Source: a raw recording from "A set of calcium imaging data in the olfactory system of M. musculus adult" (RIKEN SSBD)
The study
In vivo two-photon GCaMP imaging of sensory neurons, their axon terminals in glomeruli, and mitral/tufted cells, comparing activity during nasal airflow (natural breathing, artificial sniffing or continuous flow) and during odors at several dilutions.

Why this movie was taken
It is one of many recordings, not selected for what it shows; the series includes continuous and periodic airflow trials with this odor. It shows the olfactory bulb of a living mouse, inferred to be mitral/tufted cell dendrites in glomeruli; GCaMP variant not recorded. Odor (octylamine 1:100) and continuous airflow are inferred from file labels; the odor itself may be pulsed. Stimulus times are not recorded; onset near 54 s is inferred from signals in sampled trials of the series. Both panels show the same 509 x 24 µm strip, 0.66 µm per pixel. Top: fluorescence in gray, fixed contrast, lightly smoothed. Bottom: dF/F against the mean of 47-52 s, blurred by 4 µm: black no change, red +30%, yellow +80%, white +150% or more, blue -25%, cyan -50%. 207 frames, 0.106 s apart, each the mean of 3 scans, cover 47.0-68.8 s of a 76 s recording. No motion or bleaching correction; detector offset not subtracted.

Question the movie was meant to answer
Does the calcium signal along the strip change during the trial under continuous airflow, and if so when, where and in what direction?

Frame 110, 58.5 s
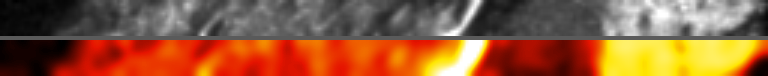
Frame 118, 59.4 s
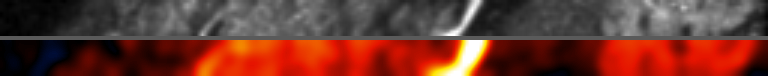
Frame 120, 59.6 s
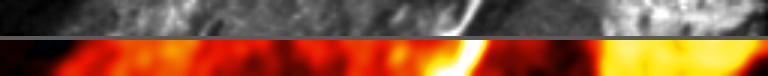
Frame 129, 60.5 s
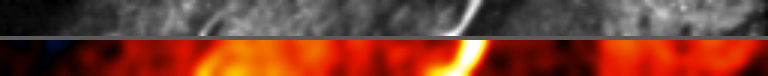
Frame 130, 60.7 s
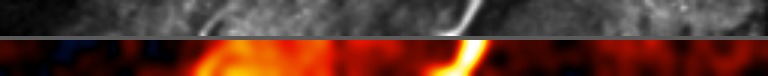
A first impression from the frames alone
A skipped neighbour pulse shows that the delayed glomerulus does not fall on its own: fast decline during pulses, slow decline once the neighbours go quiet. Seen: during the pulse train, calcium in the delayed neuropil drops from its peak (35-50%) to about 20-25% within 0.2-0.3 s as the early groups brighten (clear at 59.6 s). After the last pulse the early groups fail to rise, and the same neuropil stays at 40-50% through 61.0 s, needing about two seconds to reach 20-25% (62.8 s). Inference: passive clearance with fixed kinetics cannot give both speeds. Either the early glomeruli cut the delayed one off each cycle through interglomerular inhibition (short-axon or periglomerular cells are known to provide it), or its own drive outlasts the odor. The notes treated the fast fall as possible passive clearance and did not use the missing pulse as a natural experiment.

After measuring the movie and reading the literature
A missing odor pulse leaves one glomerulus brighter
In one late-responding patch of a mouse olfactory bulb, the calcium signal fell sharply around the start of each repeated odor pulse but stayed higher when no further pulse came (3 of 3 recordings of the same strip), which a simple fade-out cannot explain, though what holds the signal down was not tested.

What could not be tested comes first. The only missing pulse in each trial is the one after the train, so omission and odor offset are inseparable. There are no stimulus, flow, sensory-input or pharmacology data. The cause is therefore inferred.

During octylamine pulses every 0.60 s most of the strip brightens together, and one patch about 80 µm wide brightens 0.12-0.20 s later. When the next pulse is missing, this patch stays above all seven preceding cycles at the same phase in 3 of 3 recordings of one strip, in both panels. Treating each ordinary cycle as a false omission gives differences of at most 0.03-0.08 dF/F, against 0.17-0.43 for the real one. In the two continuous-airflow trials its fall slows from about 0.7-0.8 to 0.11-0.14 dF/F per second. The periodic trial rebounds, with clean-air sniffs still running. Most of the strip does the opposite (64-77 of 96 columns fall below all cycles). The early groups follow their usual fall until about 0.3 s and R then undershoots, so slow indicator kinetics or a late-ending pulse is unlikely. Passive clearance on a non-rising pedestal cannot produce this sign.

Could data handling have done it? Frames are means of three scans, 0.106 s apart, which blurs timing equally for all columns but cannot make one patch rise while neighbours fall. The excerpt contains the whole train and 8 s after it. Colour decoding changes amplitudes, not sign. Shifts are tiny in plane; axial motion is untested.

Several measurements go against the strong reading. The first pulse shows no dip from rest. The decay to the raised plateau has tau 0.21-0.43 s, so 'slow kinetics' is the wrong description. Whether the patch turns down before its neighbours rise depends on the method: extrapolated onsets lead R and M by 0.12-0.14 s in continuous trials, but a z>3 criterion leaves 0.02-0.05 s in most comparisons and reverses against M in the periodic trial. Simultaneous events can mimic about 0.05 s. Neighbour-driven inhibition is thus neither supported nor excluded.

Remaining accounts are sensory-driven feedforward inhibition, direct odor suppression of this receptor's input, neighbour output, or an offset excitation. OFF activity and release from inhibition in mouse M/T glomeruli are already described (PMC13066794), and suppressed glomeruli often show suppressed glutamate (PMC8059884). What remains is a single-glomerulus case with a cycle-matched comparison. The source paper could not be read. Random single-pulse omission with glutamate imaging would decide.

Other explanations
1. Passive clearance with fixed kinetics and a non-rising pedestal: rejected, 3 of 3 movies; R shows fast falls are resolvable.
2. Offset excitation or prolonged own drive, no per-pulse inhibition: open, about 25%. For: the only omission always coincides with odor end; D holds a raised plateau for seconds; L also rises 1-2 s after odor end. Against: alone it must start within one cycle.
3. Odor suppressing this receptor's sensory input, with release: open, about 20%. For: PMC8059884. Against: D is strongly excited at onset without a dip.
4. Inhibition by imaged neighbours: open, about 20%. For: antiphase. Against: D's extrapolated departure leads R and M by 0.12-0.14 s in 2 of 2 continuous trials. But the lead over adjacent L in 17con is only 0.03-0.09 s, and 20per leads are 0.06-0.14 s. A synthetic test gives 0.05-0.06 s (95% limit 0.09-0.105 s) for truly simultaneous events with a cooperative indicator.
5. Motion: in-plane mean shift in D under 0.25 enlarged px; axial motion untested, but neighbouring columns change oppositely.
6. Longer last pulse or valve-flow change: early groups fall normally until about 0.3 s; flow change untested.
7. Averaging or excerpting: see full report; cannot create the sign.

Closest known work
Nearest: PMC13066794 (opened, passages): mouse M/T glomerular calcium; odor offset gives activity anticorrelated with odor-evoked activity, including rebound after suppression, suggested to be release from odor-evoked inhibition. Same: signal type and opposite changes at offset. Differs: 5 s presentations, population level; in the passages read no pulse train or cycle-by-cycle comparison. What is left as new: a glomerulus that is excited by the odor, in antiphase, whose within-cycle fall is missing when the next pulse is missing; one glomerulus only.
PMC8059884 (opened, passages): suppressive M/T calcium nearly always accompanied by glutamate suppression, little evidence for lateral inhibition; supports rival 3.
PMC8578712 (opened, passages): GABA-B block leaves inhalation-linked glutamate timing unchanged and M/T suppression persists.
PMC6597857 (opened, passages): inhalation-linked suppression rare at 0.25 Hz, more common awake or at 2 Hz.
PMC6397952 (opened, passages): M/T units signalling concentration decrements across sniffs.
PMC8127944 (opened, passages): plume tracking; no such effect in those passages.
PMC6367436 (not opened, abstract only): sparse lateral inhibition.

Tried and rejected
Measurements against or not helping the reading:
- First-pulse suppression: no dip in 3 of 3.
- Time constants: post-train tau 0.21-0.43 s, not clearly slow.
- Time to lose 0.15 dF/F: 0.12-0.27 s in train vs 0.64, 0.34, 0.27 s last; 20per last (0.27 s) is near the train range, and one 18con cycle failed (3.22 s). Not relied on.
- Lead of D over neighbours: found by extrapolation, mostly shrinks to 0.02-0.05 s against R and M with z>3 and reverses against M in 20per. My earlier claim that timing argues against the neighbours is withdrawn to 'undecided'.
- Region Q rises at omission in 20per but falls in both continuous trials.
- Whole-strip phase correlation gave wild outliers after the train; replaced by a bounded shift search.

